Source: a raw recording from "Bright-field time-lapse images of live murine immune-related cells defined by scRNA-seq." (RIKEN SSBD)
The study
The depositors filmed single live mouse cells without labels, then isolated each with an automated cell picker and assigned its type by single-cell RNA sequencing. One set covers three cell lines (T cell, leukemia, hematopoietic progenitor); the other covers primary blood CD4+ T, CD8+ T and B cells.

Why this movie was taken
It is one of many recordings in a collection pairing live-cell images with sequencing-defined types, and was not chosen for any event. It shows one leukemia-line cell; the file name suggests the three lines were imaged as a mixture. Greyscale bright field, 20x objective, one focal plane; brightness is optical contrast and depends on focus, not a reporter. 30 frames, 1 min apart, 0 to 29 min. The field is 32 x 32 µm, enlarged 4x to 0.08 µm per pixel, with fixed contrast and no frames dropped or averaged. The crop appears re-centred on the cell (inferred), so travel across the dish cannot be read. No treatment or stimulus is recorded; medium, temperature and substrate are unknown. No structures are labelled.

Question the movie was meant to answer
The record states no specific question for this movie; it can be asked what the cell's outline, surface and internal texture look like over 29 min, and whether they change.

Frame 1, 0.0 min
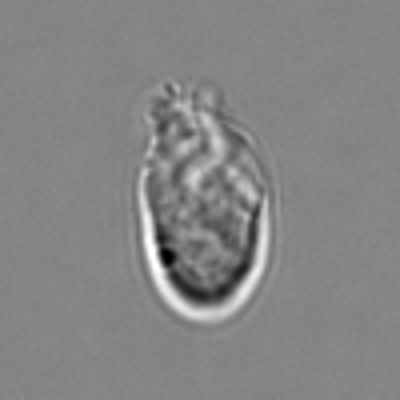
The system is a single mouse leukemia-line cell, a blood-lineage cell with a large nucleus, a thin shell of cytoplasm and a membrane held in shape by cortical actin and myosin. In related white cells, local actin polymerisation pushes out ruffles or protrusions, while myosin contraction rounds the cell body, drives blebs and pulls in the rear. No stimulus is recorded, so the movie samples how the cell's shape, surface and interior behave unprompted over 29 minutes.

The cell is already polarised rather than a resting sphere: it is about 19 µm long and 10–11 µm wide, with two unlike ends. One end is smooth and domed, and its strong refractile rim suggests a thick, rounded body under even cortical tension. The other is irregular, with small knobs and folds and only a faint edge, as expected if the membrane there is thinner and ruffling or blebbing. That end could be a leading edge or a knobbly trailing uropod; one frame cannot decide. The interior is coarsely granular with no clear nuclear outline, although the nucleus probably fills much of the domed half. A compact dark body against the cortex may be a lipid droplet or dense vesicle. The largely intact outline gives no clear sign of death.

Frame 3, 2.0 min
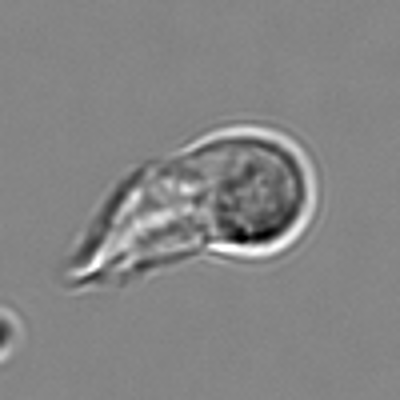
The cell is remodelling its thin end fast, within the one-minute sampling, and its shape points to an active cortex driven by actin and myosin. By 1 min the irregular end had spread into a broad, granular lobe, and beside it a smooth, nearly clear lobe 6–8 µm across had swelled out. That organelle-poor look fits a large bleb, cytosol pushed out where membrane detaches from the cortex, though an actin-driven lobe is possible.

By 2 min neither lobe remains distinct: the cell is about 21 µm long, with a round, thick head joined at a slight neck to a tapering, streaked tail. A dark body still sits beside the head's cortex; if it is the same one, the thick body probably swung round as a unit, although flow of the cell contents into the clear lobe could give a similar shape. The tail resembles a stretched uropod in outline, but its edge contrast is the reverse of the head's, so it probably lies at another height, perhaps lifted off the dish rather than adhering along its length. The re-centred crop hides travel, so front and rear remain unproven.

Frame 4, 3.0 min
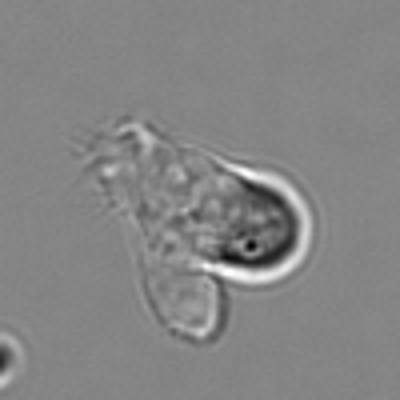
The cell has opened its narrow tail into a broad, faint-edged sheet within a minute, so its cortex there must be reorganised quickly. A smooth, organelle-poor lobe about 6 µm across again projects beside the thick body. Its edge contrast is the reverse of the head's, so it probably sits at a different height, perhaps raised off the dish. Its faintness therefore cannot show that it is thin and spread, and a bleb and an actin-driven extension both remain possible. At the sheet's opposite corner the membrane breaks into fine, hair-like processes, either retraction fibres left as the edge pulls back from the substrate or actin-based filopodia.

The head has narrowed to about 9 µm and merges into the sheet without a neck, probably as contents move into the spread region. If the neighbouring particle is stationary, the head moved less than 2 µm while the thin part reshaped around it. The dense body again lies clear of the cortex, as at 1 min, as a compact, ringed spot, consistent with a droplet or vesicle. This rapid remodelling further weakens my earlier comparison of the tail to a uropod.

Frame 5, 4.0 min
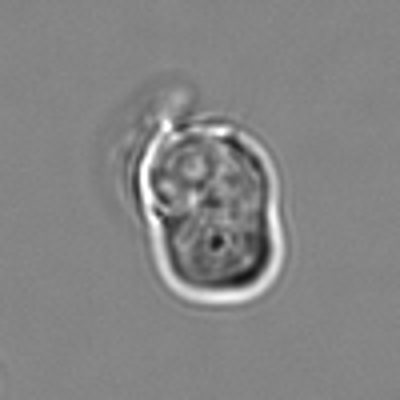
The cell has pulled its spread sheet back in and gathered into a compact body about 15 µm long and 11 µm wide. Losing so much spread area within a minute suggests that adhesions there were weak or quickly released, with actomyosin contraction probably drawing the cortex inward. The smooth lobe is gone, and the strong refractile rim, previously confined to the head, now surrounds nearly the whole cell, as expected if the formerly thin region has thickened and rounded up. A shallow waist may mark where head and retracted sheet meet.

Retraction is incomplete: at the end away from the dense body, a small knob and a blurred, curved veil remain outside the rim. They are probably a ruffle or folded membrane lifted out of the focal plane, although residual retraction fibres could contribute. Several rounded, vesicle-like structures now stand out there, perhaps vacuoles crowded together by retraction. The ringed dense body persists at the opposite end, so the old head has probably swung round.

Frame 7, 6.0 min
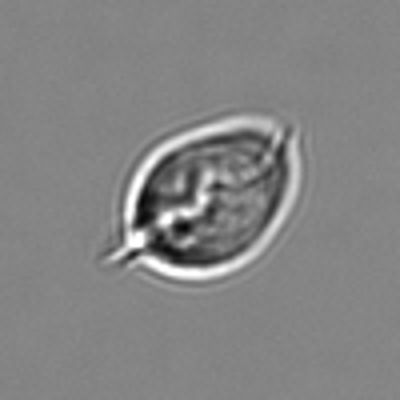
The cell keeps a contracted, thick body while remodelling its two ends, probably through brief actin-driven protrusion followed by retraction. At 5 min it bulged into a pear shape and put out a frill of small knobs and finger-like folds at the end away from the dense body. These match membrane ruffles or blebs better than residual retraction fibres. A ringed vacuole about 3 µm across lay beneath them. It could be a macropinosome, but its formation was not seen.

By 6 min the frill is gone, leaving a narrow cleft there, and the cell is lemon-shaped, about 16 µm by 10–11 µm. A new spike, about 3 µm long, projects near the dense body, probably a membrane tether or retraction fibre still holding the substrate. A zigzag refractile line runs inward from its base, perhaps a surface crease or crowded vesicles, and the vacuole can no longer be identified. Ruffles opposite a tether would suit a front and rear, but without visible travel this remains a guess.

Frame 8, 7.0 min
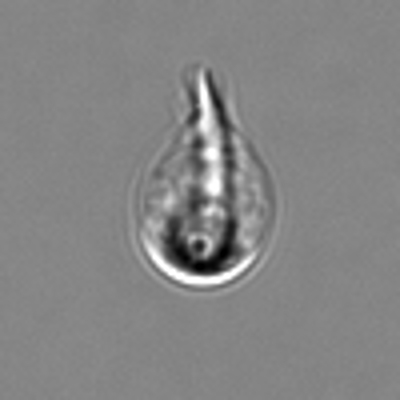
The cell has become a teardrop about 17 µm long and 11 µm wide, with a tail of about 4 µm at one end, which suggests it is pulling along one axis. A thick, beaded refractile ridge runs from the tail down the midline, replacing the zigzag line. It is probably surface membrane or crowded vesicles drawn straight by tension from cortical contraction. The contrast of the ridge and tail is the reverse of the rounded body's, so both probably lie at another height, like a raised fold, and nothing shows that the tail is held to the dish.

The strong rim survives only around the domed end, while the flanks have faint edges, so the cell has probably flattened there beside a thick central ridge, although tilt or focus could contribute. The ringed dense body now lies in the dome, opposite the tail. Either the earlier spike retracted and the cleft end drew out into a new tail, or the spike enlarged and the dense body shifted; one-minute sampling cannot decide. This weakens my suggested front and rear at 6 min.

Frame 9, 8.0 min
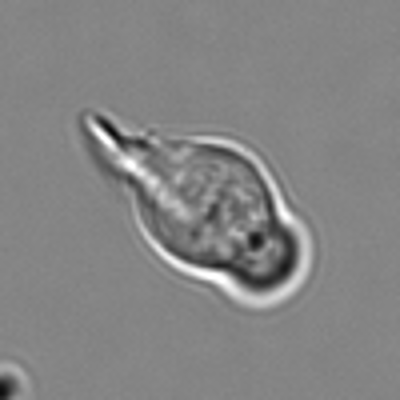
The cell has stretched along one axis, from about 17 to 21 µm, and now has two clearly opposed ends. Its tail persists as a blunt rod about 5–6 µm long, while the opposite dome has pushed out a thick, rounded lobe 6–7 µm across, set off by a shallow constriction. Contraction of the main body probably drives contents into this lobe, though actin-driven protrusion could produce it too. Granular material fills the lobe and the dense body sits at its base, so it is not an organelle-poor bleb like the candidate at 1 min.

The midline ridge has shortened and faded, remaining mainly at the tail's root, while a strong rim has returned along the flanks. The body has probably rounded up again as the fold relaxed, although a change in focus or tilt may contribute. A tail opposite a growing lobe resembles a uropod and leading end in migrating leukocytes, which makes polarity more plausible than at 7 min. Travel itself remains unproven.

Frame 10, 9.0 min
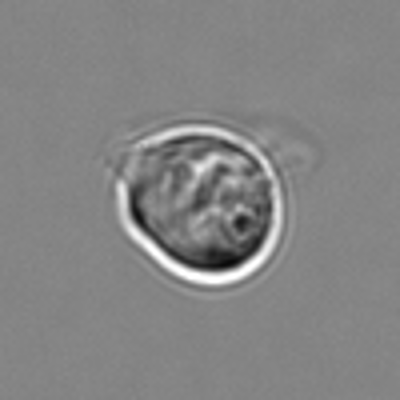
The cell has withdrawn both its tail and its lobe within a minute and rounded up, shortening from about 21 µm to a nearly circular body 12–13 µm across. Adhesion at the tail probably let go, allowing cortical actomyosin tension to pull the surface in and return the lobe's contents to the body. The strong refractile rim, now almost continuous, fits a thicker, rounder cell. A cell tipped on end could also look shorter, since one focal plane cannot show its height.

Rounding is not complete: the rim is interrupted for about 3 µm where the tail probably joined, perhaps by its folded remnant. A faint veil also extends from the flank, probably a thin, out-of-focus ruffle. The ringed dense body remains near the former lobe, while branching refractile creases replace the midline ridge, as expected if surplus membrane or vesicles are crowded by retraction. The two-ended polarity I favoured at 8 min was therefore short-lived, or is now hidden by tilt.

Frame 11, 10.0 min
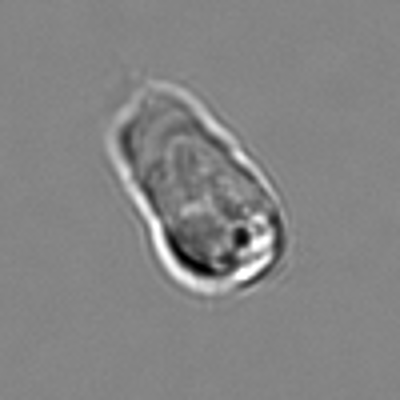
The cell has re-extended from its rounded state within a minute, becoming a blunt cylinder about 18–19 µm long and 9–10 µm wide, so rounding was a brief pause rather than a settled state. If the dense body marks the same end, the extension comes from the former tail side, now a broad lobe with a fainter rim, probably thinner and pushed out by actin or by contents squeezed forward. This would reverse the polarity suggested at 8 min, although the cell could instead have tipped back onto its side.

The branching creases have largely smoothed out, as expected if surplus membrane was taken up by extension. Strongly refractile material now sits beside the dense body where the rim is disrupted, probably crowded vesicles or membrane folds at a contracting end, though local tilt or focus could exaggerate it. The flank veil is gone, and a curved contour inside may be the nuclear edge or another fold.

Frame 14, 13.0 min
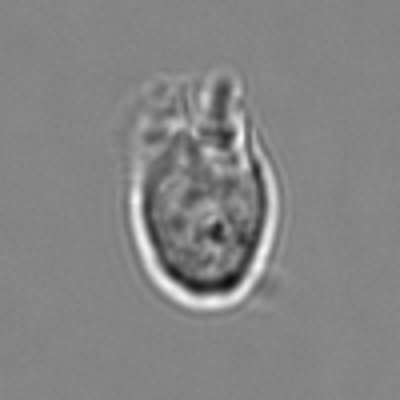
The cell keeps remodelling one end while its opposite end stays a largely smooth dome. By 11 min it had stretched to about 22 µm, with a narrow segment beyond a sharp constriction and a faint, thin veil past its tip. That veil is probably an actin-driven lamellipodium. Within the next minute the thick segment shortened into a rounded body, yet a veil persisted, now with fine straight lines. Contraction may have returned the contents, or the body may have advanced into the segment; the re-centred crop cannot separate these.

By 13 min the same end carries knobs, folds and a blunt finger 4–5 µm long, as expected if the sheet ruffles or folds as it retracts. A faint tuft about 2 µm long also appears on the dome's flank, perhaps a small ruffle or a strand still attached there. The dense body stays toward the dome, so polarity now looks steadier, although the lines could be retraction fibres at a trailing end. The refractile material beside the dense body at 10 min vanished within a minute, favouring a surface fold or tilt over crowded vesicles.

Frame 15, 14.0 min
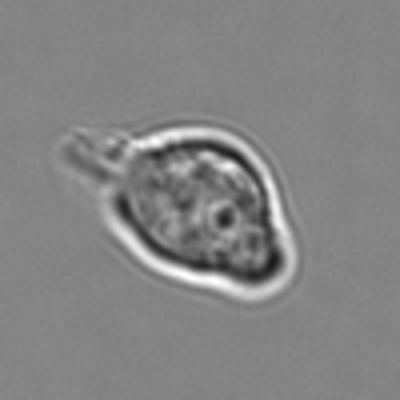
The cell has gathered its ruffled end into a narrow tail and begun to push out its formerly smooth dome, so both ends are now active. The broad crown of knobs and folds has collapsed within a minute into a faint, blurred stalk about 5 µm long, probably as cortical contraction drew the surrounding membrane into the body. The blunt finger seen at 13 min may survive as this stalk, which is thin or lifted out of the focal plane.

At the opposite end, a rounded bulge about 5 µm across carries granular material and a thick rim, more like cytoplasm squeezed forward by contraction than an organelle-poor bleb, although actin could also drive it. The ringed dense body still lies toward this end, so the whole cell has probably pivoted. The arrangement recalls the tail and lobe at 8 min and makes the ruffled end look more like a rear, weakening my lamellipodium reading at 11 min; travel remains unproven.

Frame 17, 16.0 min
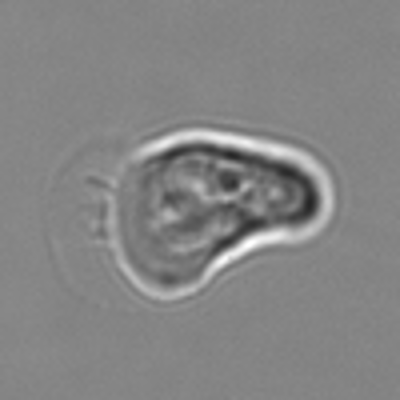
The cell has spread its formerly stalked end into a thin, fan-like sheet, probably a lamellipodium pushed out by branched actin polymerisation. By 15 min the stalk had given way to a broad, faint-edged lobe fringed by a veil, with the cell about 21 µm long. By 16 min that end is about 13 µm wide, and a smooth arc marks the sheet's edge some 5 µm beyond the body. Short dark lines lie within the sheet near its base, better matching folds or actin bundles than retraction fibres trailing past an edge.

The opposite lobe has narrowed to about 7 µm but kept its thick rim, as expected if cortical contraction holds it and squeezes contents toward the fan. The dense body stays near this lobe, so the cell has probably swivelled rather than reversed. A broad sheet opposite a thick, narrow end resembles a migrating leukocyte's front and uropod. My 14 min reading of the ruffled end as a rear therefore looks wrong, although travel remains unproven.

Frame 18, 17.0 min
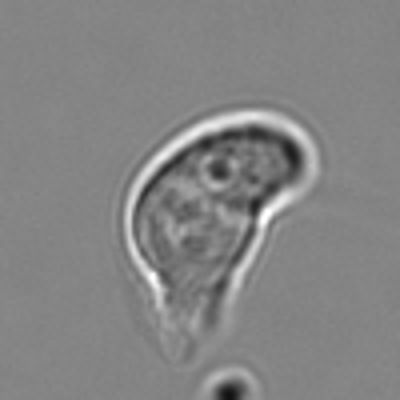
The cell has lost its fan-shaped sheet within a minute and drawn its broad end into a streaked taper, bending sharply between this end and the thick lobe. The taper narrows from about 6 µm to 2 µm, and its edges fade into lengthwise lines. These are probably folds of the collapsed sheet or actin bundles aligned by tension. The lobe and dense body keep their relative places while the notch on the concave flank deepens, so the broad end has probably swung round the lobe, perhaps through stronger cortical contraction on that flank.

Faint straight lines now run at least 6 µm outward from the thick lobe. They are probably retraction fibres, membrane strands left attached as a rear pulls in, which favours the lobe as the rear and the taper as the front; they could also be tethers steadying a lobe that is not moving.

The sheet may have folded into the taper, or retracted as a new protrusion grew beside it. A particle has entered the field beyond the taper; if it is stationary, the cell has shifted toward it, again favouring the taper as a front, but a drifting particle would look the same. The broad fan of 16 min was therefore brief, although the same polarity may have continued.

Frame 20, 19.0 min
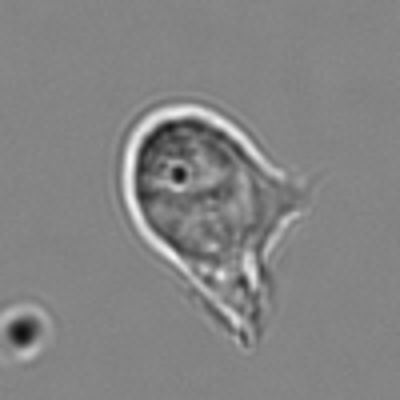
The cell has changed from a bent body with one taper into a rounded dome bearing two tapered processes, so its cortex now pulls on two points or extends in two directions. At 18 min the taper shortened into a blurred stalk with an intensely refractile, folded base, probably because it buckled or lifted out of focus as the cortex contracted. Two faint fibres then diverged from the tip of the thick lobe at the opposite end, so that end was probably still tethered.

By 19 min a pointed tail holds folds and bright vesicle-like bodies, and a second, smoother corner ends in a faint hair-like strand. This corner lies on the side where the fibres ran, so it is probably the tethered lobe drawn out at its anchor, although a new actin-driven protrusion is possible. The concave edge between the two processes suggests tension between them. The dense body lies in the dome, so the cell contents have shifted or swung away from the corner.

The particle met or overlapped the stalk, then lay about 12 µm from the cell a minute later. If it is stationary, the body moved some 10–12 µm toward the fibre side, as expected if the stalk let go and the cell recoiled along its tethers. A displaced or drifting particle could explain this too, so the taper was at most a brief front.

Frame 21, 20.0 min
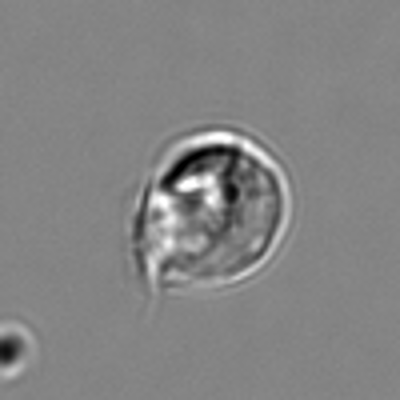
The cell has pulled in both processes and gathered into a nearly round body about 13 µm across, down from about 20 µm in length. Its adhesions probably released, letting cortical actomyosin tension haul the surface inward, much as at 9 min. One flank holds the leftovers: a faint, straight-edged membrane veil and a hair-like strand about 3 µm long, probably a folded process and a retraction fibre or tether.

Intensely refractile patches crowd beneath this flank, as expected if surplus membrane buckles into folds or vesicles are pressed together. The dense body has lost its clear ring and looks drawn out along a dark crease, so it has probably changed depth or been overlapped by a fold. Uneven rim contrast suggests that the cell is tipped, exaggerating both effects.

If the nearby particle stayed still, the body moved about 2–3 µm toward the former smooth corner while the pointed tail withdrew. The corner would then be either a brief leading edge or the anchor toward which the body was drawn. The particle's earlier displacement keeps this a guess.

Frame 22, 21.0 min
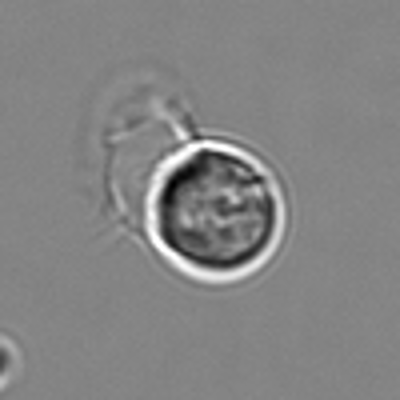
The cell has finished rounding its body while opening a thin membrane sheet on one side, so contraction and protrusion are running together in separate regions. The body is now nearly circular, about 11 µm across, and a strong, almost unbroken rim suggests a thick, evenly tensed form. The sheet reaches about 3–5 µm beyond it on roughly the flank that held the folded veil, which probably unfolded or was extended by actin.

Its near-clear interior lacks organelles, but its angular, creased edge fits a lamellipodium or ruffle better than a pressure-swollen bleb. Fine hairs at one corner may be retraction fibres or filopodia, and a refractile ridge at its base is probably a fold. The blurred outer contour may be membrane above or below focus.

The refractile patches have largely vanished within a minute, favouring surface folds over the crowded vesicles I also considered. The dense body can no longer be identified securely, so this sheet cannot be matched to an earlier end.

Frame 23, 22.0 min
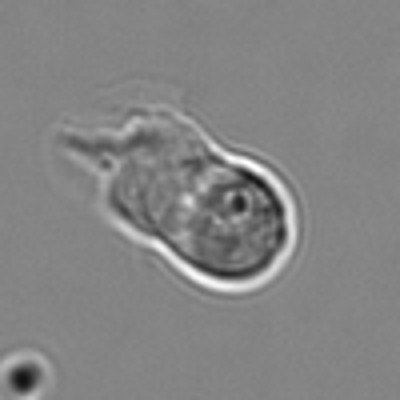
The cell has re-extended from its rounded state within a minute, as it did after 9 min. A broad, granular lobe now occupies the flank that carried the nearly clear sheet, and the cell is about 20 µm long including a tapered process of 4–5 µm. Cytoplasm has probably flowed in behind the actin-supported sheet, with cortical contraction of the dome helping to push it. The lobe's fainter rim and shallow waist suggest a thinner region joined to a thick body, although a cell tipping back onto its side could look similar.

The process is blurred and folded, probably the remnant of the sheet's creased edge or a new ruffle lifted out of focus. The ringed dense body is again distinct, in the dome opposite the lobe, supporting a change of depth or tilt for its earlier loss. If the nearby particle is stationary, the dome shifted slightly toward the lobe, favouring it as a front, but drift remains possible.

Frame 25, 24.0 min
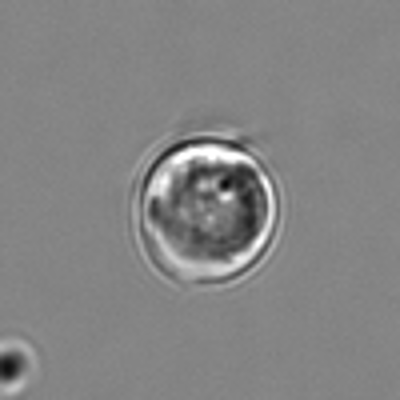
The cell has abandoned its latest extension and rounded up more completely than before, probably because the lobe lost its adhesions and cortical actomyosin tension became nearly uniform. By 23 min the lobe and tapered process had collapsed into a body about 14 µm long. Its ragged cap carried fine straight hairs on both sides, better matching retraction fibres left by the withdrawn lobe than new filopodia, though both remain possible.

By 24 min the hairs are gone and the cell is a smooth disc 11–12 µm across, with only a faint veil outside. Its edge contrast has reversed around most of the outline, one flank keeping the usual rim, while the nearby particle looks the same. Most of the cell has therefore probably risen or become more spherical, perhaps tilted and partly detached. The bright band inside the edge is probably lensing, although cytoplasm pulled away from the membrane could contribute.

If the particle is stationary, the lobe withdrew toward a dome that moved no more than about 1 µm, weakening my 22 min reading of it as a front. The outline is intact, but early injury cannot be excluded.

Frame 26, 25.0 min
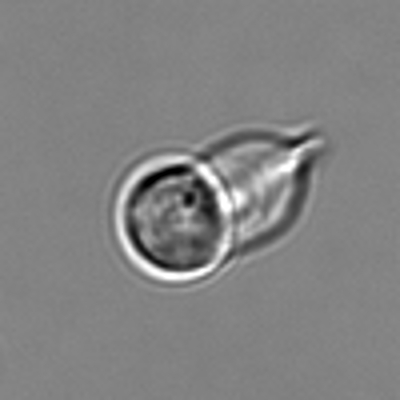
The cell has left its nearly spherical state and pushed out one broad, tapered lobe within a minute, so the complete rounding at 24 min was another reversible pause. It is now about 18–19 µm long: a smooth, round body 9–10 µm across keeps the dense body, while the lobe reaches about 7 µm beyond it and ends in a small forked tip. The lobe lacks obvious granules, but its lengthwise streaks and pointed end fit an actin-supported protrusion or folded membrane under tension better than a simple pressure-swollen bleb. Its edge contrast is the reverse of the body's, so it probably lies at another height, perhaps raised off the dish rather than spread along it.

A sharp refractile line crosses the junction. It is probably the body's own rim, marking a step between two parts at different heights, although a cortex left behind beneath displaced membrane could look similar.

The body's usual bright rim has returned, supporting a change of height or focus at 24 min and making the early injury I raised less likely. The neighbouring particle has left the field, so travel cannot be judged.

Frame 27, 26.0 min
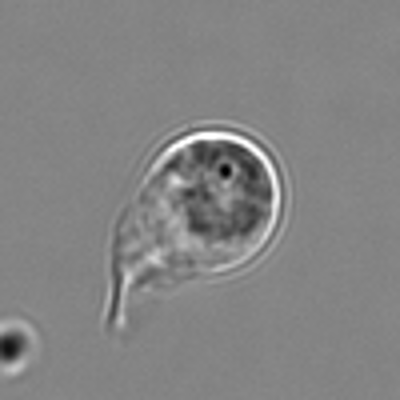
The cell has withdrawn its forked lobe and become a single teardrop within a minute, probably as cortical tension drew the lobe back while a tail formed on another flank. It is now about 19 µm long, with a dome 10–11 µm across and a straight tail of 4–5 µm that may be held by adhesion at its tip.

The particle has reappeared beyond the tail. If it is stationary, the body and dense body lie within about 2 µm of where they stood at 24 min. The body therefore neither advanced into the lobe nor travelled toward the particle; only the tail reached that way. The dense body also keeps nearly the same place in the body as at 25 min, so its position opposite the tail reflects where the tail formed, and a large swivel is unlikely. The tail may be a new outgrowth, or the lobe's remnant swung round a steady body.

The sharp line between body and lobe has gone and granular cytoplasm runs continuously toward the tail, which favours a step in height or a fold over a cortex left behind. A darker, mottled region about 7 µm across in the dome is probably the nucleus. The dense body overlaps it, so a nuclear structure such as a nucleolus cannot be excluded.

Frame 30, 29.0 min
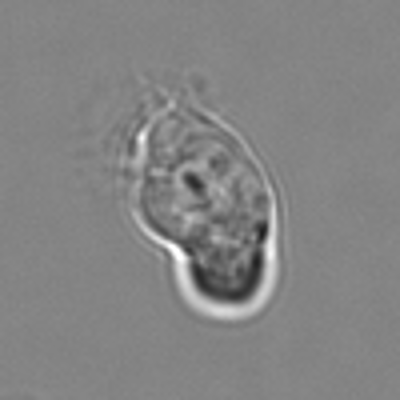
The cell has replaced its tail with a smooth lobe, rounded up and extended again, so it is still cycling between contraction and extension as the recording ends. At 27 min a thick-rimmed, fairly clear lobe swelled where the tail had been. It was probably a bleb or cytoplasm pushed out by contraction, while the dense body's end carried a folded membrane cap and spike. By 28 min the lobe was gone from a round body about 11 µm across, leaving a blurred, folded stalk beside the dense body, probably lifted out of the focal plane because its contrast is reversed. If the particle is stationary, the body stayed within about 2 µm of its 26 min place through both changes.

By 29 min the cell is about 17 µm long, with a thick, granular lobe opposite a ragged end whose fine hairs and faint veil are probably retraction fibres and a thin ruffle. The particle has left the field, so the cell may finally have moved about 2 µm or more, but front and rear remain unproven. A blurred, elongated spot may be the dense body at another depth.

At 27 min the dense body lay against the cap, making the nucleolus I allowed at 26 min unlikely. The outline is intact, and repeated recovery argues against the injury I raised at 24 min.

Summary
This leukemia-line cell behaves as a soft body whose cortex alternates between extension and contraction. Actin polymerisation probably pushes out sheets and ruffles, while actomyosin tension gathers the surface and squeezes cytoplasm into lobes; neither protein was labelled. The cell began polarised, with a smooth dome and a ruffled end (0 min), then formed a broad sheet (3 min) and withdrew it within a minute (4 min). It became a teardrop (7 min), stretched to about 21 µm with a tail opposite a lobe (8 min), and rounded to 12–13 µm (9 min). It re-extended at 10 min, reached about 22 µm at 11 min, shortened again at 12 min, and put out a stalk (14 min) and a fan-like sheet (16 min). Faint fibres trailed from the opposite lobe at 17–18 min, the best hint of a tethered rear. Near-round states returned at 20–21, 24 and 28 min, each followed by extension within one to two minutes. At 29 min it again had a thick lobe opposite a ragged end. The re-centred crop hides travel, so front and rear were never established. If a neighbouring particle is stationary, the body jumped some 10–12 µm between 18 and 19 min, then stayed within about 3 µm from 20 to 28 min while its processes came and went.

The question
The movie answers the question partly. The outline clearly changes, from elongated or teardrop-shaped (0, 7, 8 min) to nearly circular (9, 21, 24 min) and back (10, 22, 25 min). The surface changes too: smooth, thick-rimmed regions coexist with knobs (0, 13 min), a stalk (14 min), thin sheets (16, 21 min) and hair-like processes (23, 29 min). Some processes (2, 3, 7, 25, 28 min) have reversed edge contrast and were probably raised out of the focal plane rather than spread on the dish. The interior stays granular, with transient creases and a dense body that recurs but is not always identifiable (21 min). Its texture is less certain, since focus, tilt and thickness alter contrast, and the nucleus was never securely outlined. One cell cannot show whether this behaviour typifies the line: of three other recordings of it, one cell cycled through similar tails and lobes, while another stayed almost round.

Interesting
The cell rounded up repeatedly and recovered, at irregular intervals (9, 20–21, 24, 28 min), and from 20 min apparently with little net travel. This could reflect pulses of cortical contractility or intermittent adhesion. I am confident of the shape changes but not the cause, and the lack of travel rests on one particle. Myosin or ROCK inhibition, filming every few seconds with an uncropped field, and comparing adhesive with non-adhesive substrates would separate these.

A nearly clear sheet at 21 min was followed by a granular lobe on the same flank at 22 min. Actin may open a space that cytoplasm then fills, a sequence I hold with moderate to low confidence because tilt could mimic it. Membrane and F-actin reporters imaged in three dimensions would test it, and would distinguish sheets from blebs.

A dense body, ringed at 7 and 14 min, probably persists as one structure, and could be a lipid droplet or vesicle. It kept its place to within about 1 µm of the particle's frame at 22, 23, 24 and 26 min while lobes and a tail came and went. Its persistence is likely, its identity unknown. Lipid-droplet, lysosome and nuclear dyes would identify it, and continuous tracking could distinguish whole-cell rotation from internal flow.

